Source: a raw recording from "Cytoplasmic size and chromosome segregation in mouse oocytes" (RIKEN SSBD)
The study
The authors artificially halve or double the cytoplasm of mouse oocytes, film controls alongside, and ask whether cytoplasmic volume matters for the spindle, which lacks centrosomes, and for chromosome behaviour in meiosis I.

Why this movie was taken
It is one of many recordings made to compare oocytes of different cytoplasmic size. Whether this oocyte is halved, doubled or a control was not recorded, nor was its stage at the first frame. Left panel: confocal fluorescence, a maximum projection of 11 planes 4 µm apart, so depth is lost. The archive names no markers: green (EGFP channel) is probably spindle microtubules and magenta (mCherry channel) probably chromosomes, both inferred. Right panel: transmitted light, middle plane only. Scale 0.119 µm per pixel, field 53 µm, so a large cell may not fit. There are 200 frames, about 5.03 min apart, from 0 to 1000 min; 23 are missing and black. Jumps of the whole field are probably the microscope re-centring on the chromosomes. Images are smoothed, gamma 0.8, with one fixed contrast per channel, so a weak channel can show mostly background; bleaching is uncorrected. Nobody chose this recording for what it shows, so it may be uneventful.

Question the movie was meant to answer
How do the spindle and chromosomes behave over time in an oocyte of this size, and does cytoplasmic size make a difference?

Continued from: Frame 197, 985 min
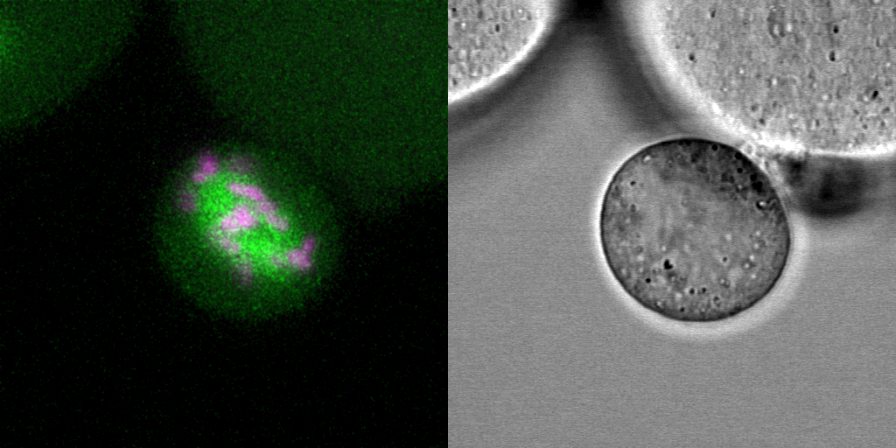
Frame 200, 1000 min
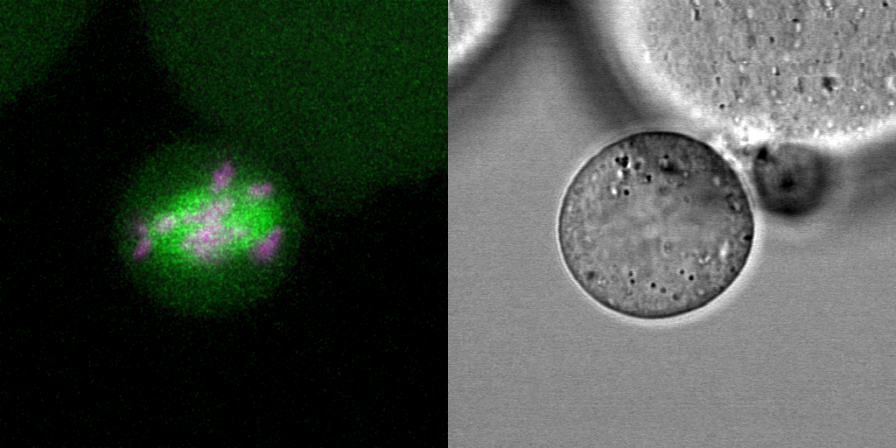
The small cell keeps its chromosomes spread over a spindle-like microtubule array, with no sign of segregation, while the array turns onward by roughly another 120° in 15 min. From 995 to 1000 min dark cytoplasmic granules appear to shift clockwise around the cell, the same direction as the array, though by less than its 45°. This still favours whole-cell rolling over an internally driven swivel, without excluding some independent movement of the array.

The turn stays mostly within the image plane, so the array is seen from the side throughout. Several chromosomes stay beyond the microtubules at both ends and along one side, around a broad central group, and a side view places them truly off any equator. Misalignment is therefore likelier than a tilted plate. These outliers may lack stable attachments, perhaps because the array nearly spans the cell, but neither cause can be tested here. The round outline shows no furrow. The dark, 8 µm body beside the cell was already there at 985 min and shows no marker signal, so it is not a product of division now.

The recording ends without resolving this cell's origin or the followed oocyte's segregation. That oocyte had held a bipolar spindle through a long delay, but a single cell of unrecorded treatment cannot show whether cytoplasmic size caused it.

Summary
A mouse oocyte in meiosis I must build a bipolar spindle without centrosomes, probably from chromosome-driven microtubule assembly and many organising centres, then align paired homologues before separating them. This oocyte began with an intact nucleus at 0 min, and its envelope broke down between 20 and 25 min. Microtubules appeared at the chromatin by 40 min and surrounded it by 60 min, and bivalents ringed a microtubule ball by 106 min. The ball stretched into a two-poled spindle between about 171 and 196 min, and the bivalents gathered into a ragged equatorial band by 231 min. The oocyte then held its homologues together through 945 min, about 15 h after breakdown, with no anaphase or polar body seen. Its spindle alternated between barrel views, about 22 by 13 µm, and round views, as at 477 and 779 min. This was probably turning or whole-cell rolling rather than collapse. Meanwhile its centre crept from about 20 to 10 µm from the nearest cortex. A 22 µm cell entered view from 784 min. Its chromosomes remained scattered along its own microtubule array to 1000 min, and the followed oocyte's chromosomes left view after 950 min.

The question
The movie answers this partly. It describes spindle and chromosome behaviour well up to alignment: the nucleus at 0 min, the ball at 106–126 min, bipolarity at 191 min, a band at 231 min, and side views at 618 and 834 min. Round views at 477 and 779 min leave alignment uncertain because depth is lost. Segregation is not answered, because none occurred by 945 min.

The effect of cytoplasmic size is not answered. The diameter of about 52 µm makes a halved oocyte plausible. Two oocytes filmed the same day were larger, about 66–78 µm by partial outlines, and both entered anaphase within 7 h of breakdown; a third recording was still in metaphase I about 8.5 h after breakdown when it ended. Treatment was unrecorded for all of them, so none is a matched control. The small cell's scattered chromosomes (814–1000 min) are suggestive, but its origin is unknown.

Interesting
First, the oocyte delayed anaphase for many hours despite early bipolarity, more than twice the time two others needed. Persistent checkpoint signalling from a few poorly attached bivalents could explain this. That response has been called weak in full-sized oocytes (PMC3898714), but a single bivalent can delay anaphase in halved ones (PMC3220673). Phototoxicity or handling are alternatives, although the other oocytes divided under similar filming. The delay is clear; its cause is uncertain. Kinetochore MAD2, a securin reporter and MPS1 inhibition would test the checkpoint, with dimmer imaging as a control.

Second, the spindle turned repeatedly while drifting only slowly off centre. This could mean weak actin anchoring, or rolling of a cell with no evident zona. Rolling alone would explain the turning but not a change in true depth below the cortex. Reorientation is fairly certain and the drift probable; the mechanism is not known. Cortical landmarks, actin imaging and immobilised oocytes would separate these.

Third, the small cell has roughly one-thirteenth of the oocyte's volume, yet its array is thinner but nearly as long, about 15–18 µm, with chromosomes at its ends. Length may scale weakly with volume, and crowding may hinder alignment. But a first polar body in another of these recordings also strewed its chromosomes along microtubules, so the cell may be a polar body rather than a small oocyte fragment. Misalignment is fairly secure; the explanation is speculative. Fragments of graded volume with known origin and chromosome content, imaged in 3D with kinetochore markers, would test this.

